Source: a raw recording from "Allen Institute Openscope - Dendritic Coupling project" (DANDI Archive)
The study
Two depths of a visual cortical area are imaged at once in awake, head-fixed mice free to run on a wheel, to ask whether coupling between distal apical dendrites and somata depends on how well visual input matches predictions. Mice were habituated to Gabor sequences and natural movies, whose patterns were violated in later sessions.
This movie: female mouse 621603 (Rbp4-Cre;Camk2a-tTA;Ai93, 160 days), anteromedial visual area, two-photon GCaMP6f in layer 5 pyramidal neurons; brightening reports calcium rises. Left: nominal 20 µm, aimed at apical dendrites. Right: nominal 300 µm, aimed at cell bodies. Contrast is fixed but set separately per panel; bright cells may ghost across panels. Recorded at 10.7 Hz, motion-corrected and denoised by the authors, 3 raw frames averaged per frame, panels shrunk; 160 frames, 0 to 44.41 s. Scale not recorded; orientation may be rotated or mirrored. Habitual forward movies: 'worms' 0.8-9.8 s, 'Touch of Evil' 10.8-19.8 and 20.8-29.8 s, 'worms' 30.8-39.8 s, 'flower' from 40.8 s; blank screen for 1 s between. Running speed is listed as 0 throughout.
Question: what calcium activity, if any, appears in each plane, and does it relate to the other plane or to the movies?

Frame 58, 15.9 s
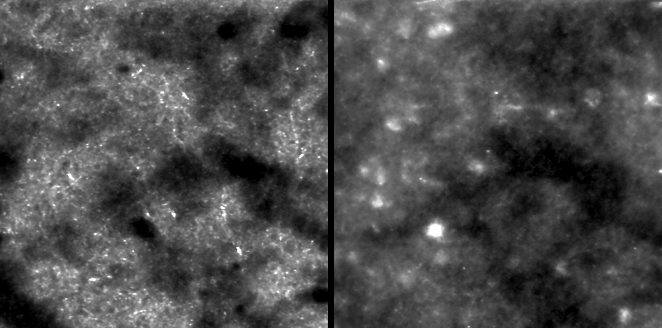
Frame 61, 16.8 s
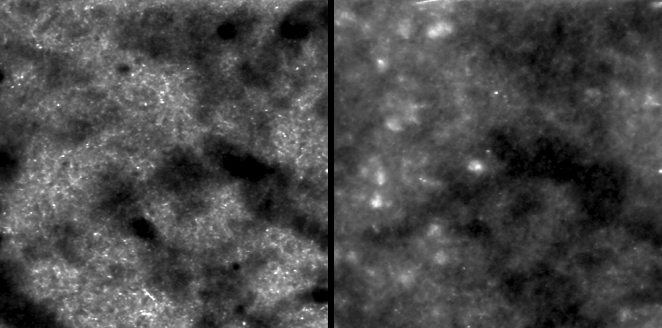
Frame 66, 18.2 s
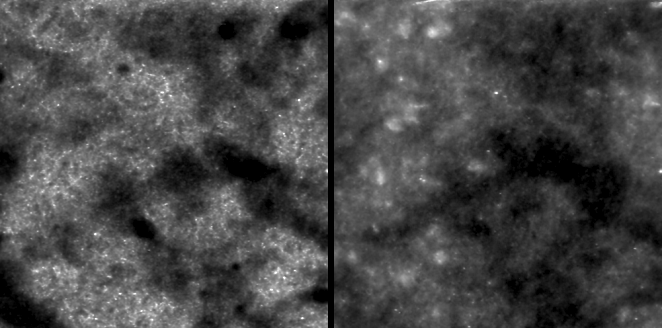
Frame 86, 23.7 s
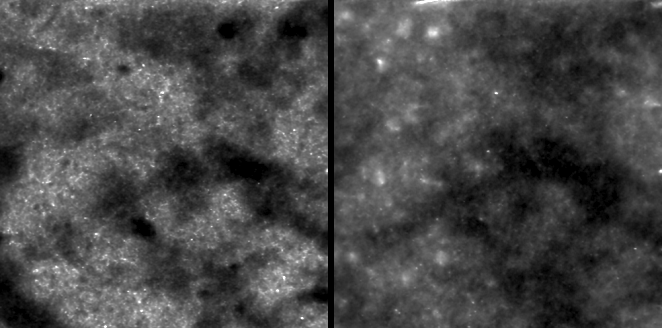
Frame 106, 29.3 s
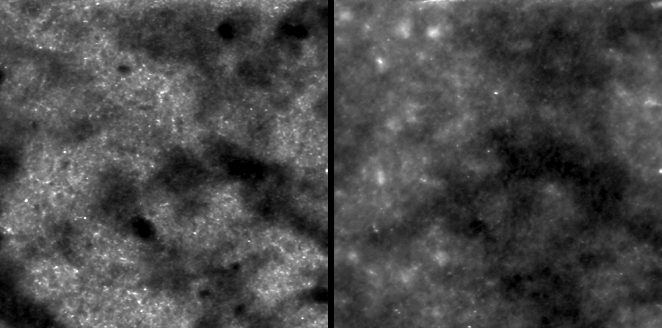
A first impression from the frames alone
The same tuft branches light with the same deep soma twice, 22 s apart, but not as an identical set. Seen: this soma saturated at 15.9-16.2 s and again at 38.3-38.5 s. At least three thin tuft segments lit both times, and more segments joined at 38.0-38.3 s. The segments are thin and displaced from the soma, which argues against ghosting. Inference: the shared segments are one neuron's own tuft, and the extra ones could show variable invasion of that tuft from burst to burst. The alternatives are a plane shift that exposes different branches, or a second correlated cell.

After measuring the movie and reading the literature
One neuron's dendrites light with its cell body, twice
In both of a deep brain cell's two strong bursts, 22 seconds apart, the same three bits of surface dendrite lit up with it, but why other bits joined only the second time cannot be settled from this clip.

Two tests that this claim needs could not be run: tracing a trunk, and averaging over the whole session. The one available test of axial drift found none. What follows rests on one cell and two events.

Seen: a layer 5 cell body in the deep plane fires strongly at frames 57-60 and 137-140. Three thin segments in the superficial plane, 51-70 px from its centre, brighten at 2 of 2 events and at no other time (z 10-24). A search for pixels active at two chosen moments and nowhere else returns exactly these three, and at most one for 223 random pairs of moments. Panel crosstalk does not explain displaced segments. Neighbour A fires at both times but also as strongly three frames after the first peak, without them. Inferred: they are this cell's own tuft (about 80%).

Also seen: the sets differ. Pieces near (204,72), (208,82) and (140,180) are prominent only at the second burst, while two shared segments weaken. Two of these extras were weakly lit the first time. Two further extras sit on the soma's own position, where a ghost is possible. Most event-1-only segments follow other active cells.

The cause is untested. I lean, at about 45%, to a small change of imaging plane. All three shared segments changed shape more than identical shapes plus noise would, without whole-image lateral motion. In a later session of this mouse, one piece of another cell's tuft lies about 10 px away at the first of three events, soon after running. Against this, resting structure is stable, other cells' segments also vary, and local hot spots could look the same. Variable invasion and an unseen second cell stay open at about 25% each.

Processing matters. The frames are denoised over time and averaged in threes, and the soma is clipped. That could not produce three displaced segments twice, but it can distort amplitudes and shapes, and it inflates within-event agreement.

Repeats: 1 of 4 other movies shows a clear case. There, none of five segments lit at a weaker event of that soma, and in another animal five segments lit at only 2 of 6 similar events, a warning that two coincidences do not prove ownership. Neither burst recurs at the same point in the other showing of its clip.

Shared soma-tuft calcium is established in V1 layer 5 cells, with branch-specific events under 3% and explicit warnings about dense labelling (PMC6974354). Variable back-propagation is reviewed in PMC13050696. What is left is an ordinary example in AM plus an open question for a z-stack.

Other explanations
1. Variable invasion of S's tuft: about 25%. For: roughly similar soma halo, opposite changes in different segments, no measured drift. Against: weak event-1 signal in two extra branches, and shape change inside shared ones.
2. Extra segments from another cell active at event 2: about 25%. Somata in view fit badly: E (6,113) is already high at frame 136, B (171,30) rises at 139, the segments jump at 137; A (202,44) peaks equally at frame 61 without the shared segments. A cell outside the deep view or plane was not testable.
3. Ghosting: rejected for the displaced segments; possible for (226,103) and (234,110). The left panel rises at bright soma positions (e.g. 9.5 for 69 in the deep panel).
4. Denoising, averaging or display (about 5% as sole cause): it cannot make separate thin segments at two moments, but it can distort relative amplitude, shape and timing.
5. Visual drive: not supported. S fired 5 s into 'Touch of Evil' and about 7.4 s into 'worms', 0 of 2 at the same point of the other showing.

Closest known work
Nearest: PMC6974354 (opened), awake mouse V1 layer 5, soma, trunk and tuft GCaMP6. Same: tuft branches of one cell light together with the soma. Branch-specific events were under 3%, mostly small and near threshold; it warns that dense labelling, overlapping branches and small ROIs mimic local signals. Differs: V1, sparse labelling and reconstruction; here AM, dense labelling, two bursts, no reconstruction. Left as new: only an example in AM, not a new phenomenon.
PMC13050696 (opened): review of stochastic and branch-specific failure of back-propagating spikes in tufts; would cover the variable-invasion reading.
PMC10192216 (opened): related OpenScope data; no coupling of identified soma-tuft pairs in the passages read.
PMC7318612 (abstract only): z-motion artefacts in awake imaging and their correction with a reference volume.
PMC10860604 (abstract only): pattern-violation responses in somata and apical dendrites.

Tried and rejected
Rejected: one common gain; lateral shift; somata A, B or E as owner; chance overlap. S was not found active in rec_15983804. The unfiltered repeat scan mixed in ghosts and other cells' segments. The slow, noisy segment (64,133) was dropped.
Results against my reading: no structural drift. In rec_15983804 none of five segments lit at the weaker event at frame 15 (soma 168 against 365-407). In rec_15984574 five segments lit at 2 of 6 similar somatic events, so a segment can pair with a soma twice without reliable coupling; their owner is unknown. Segments of cells J and H also vary between events.

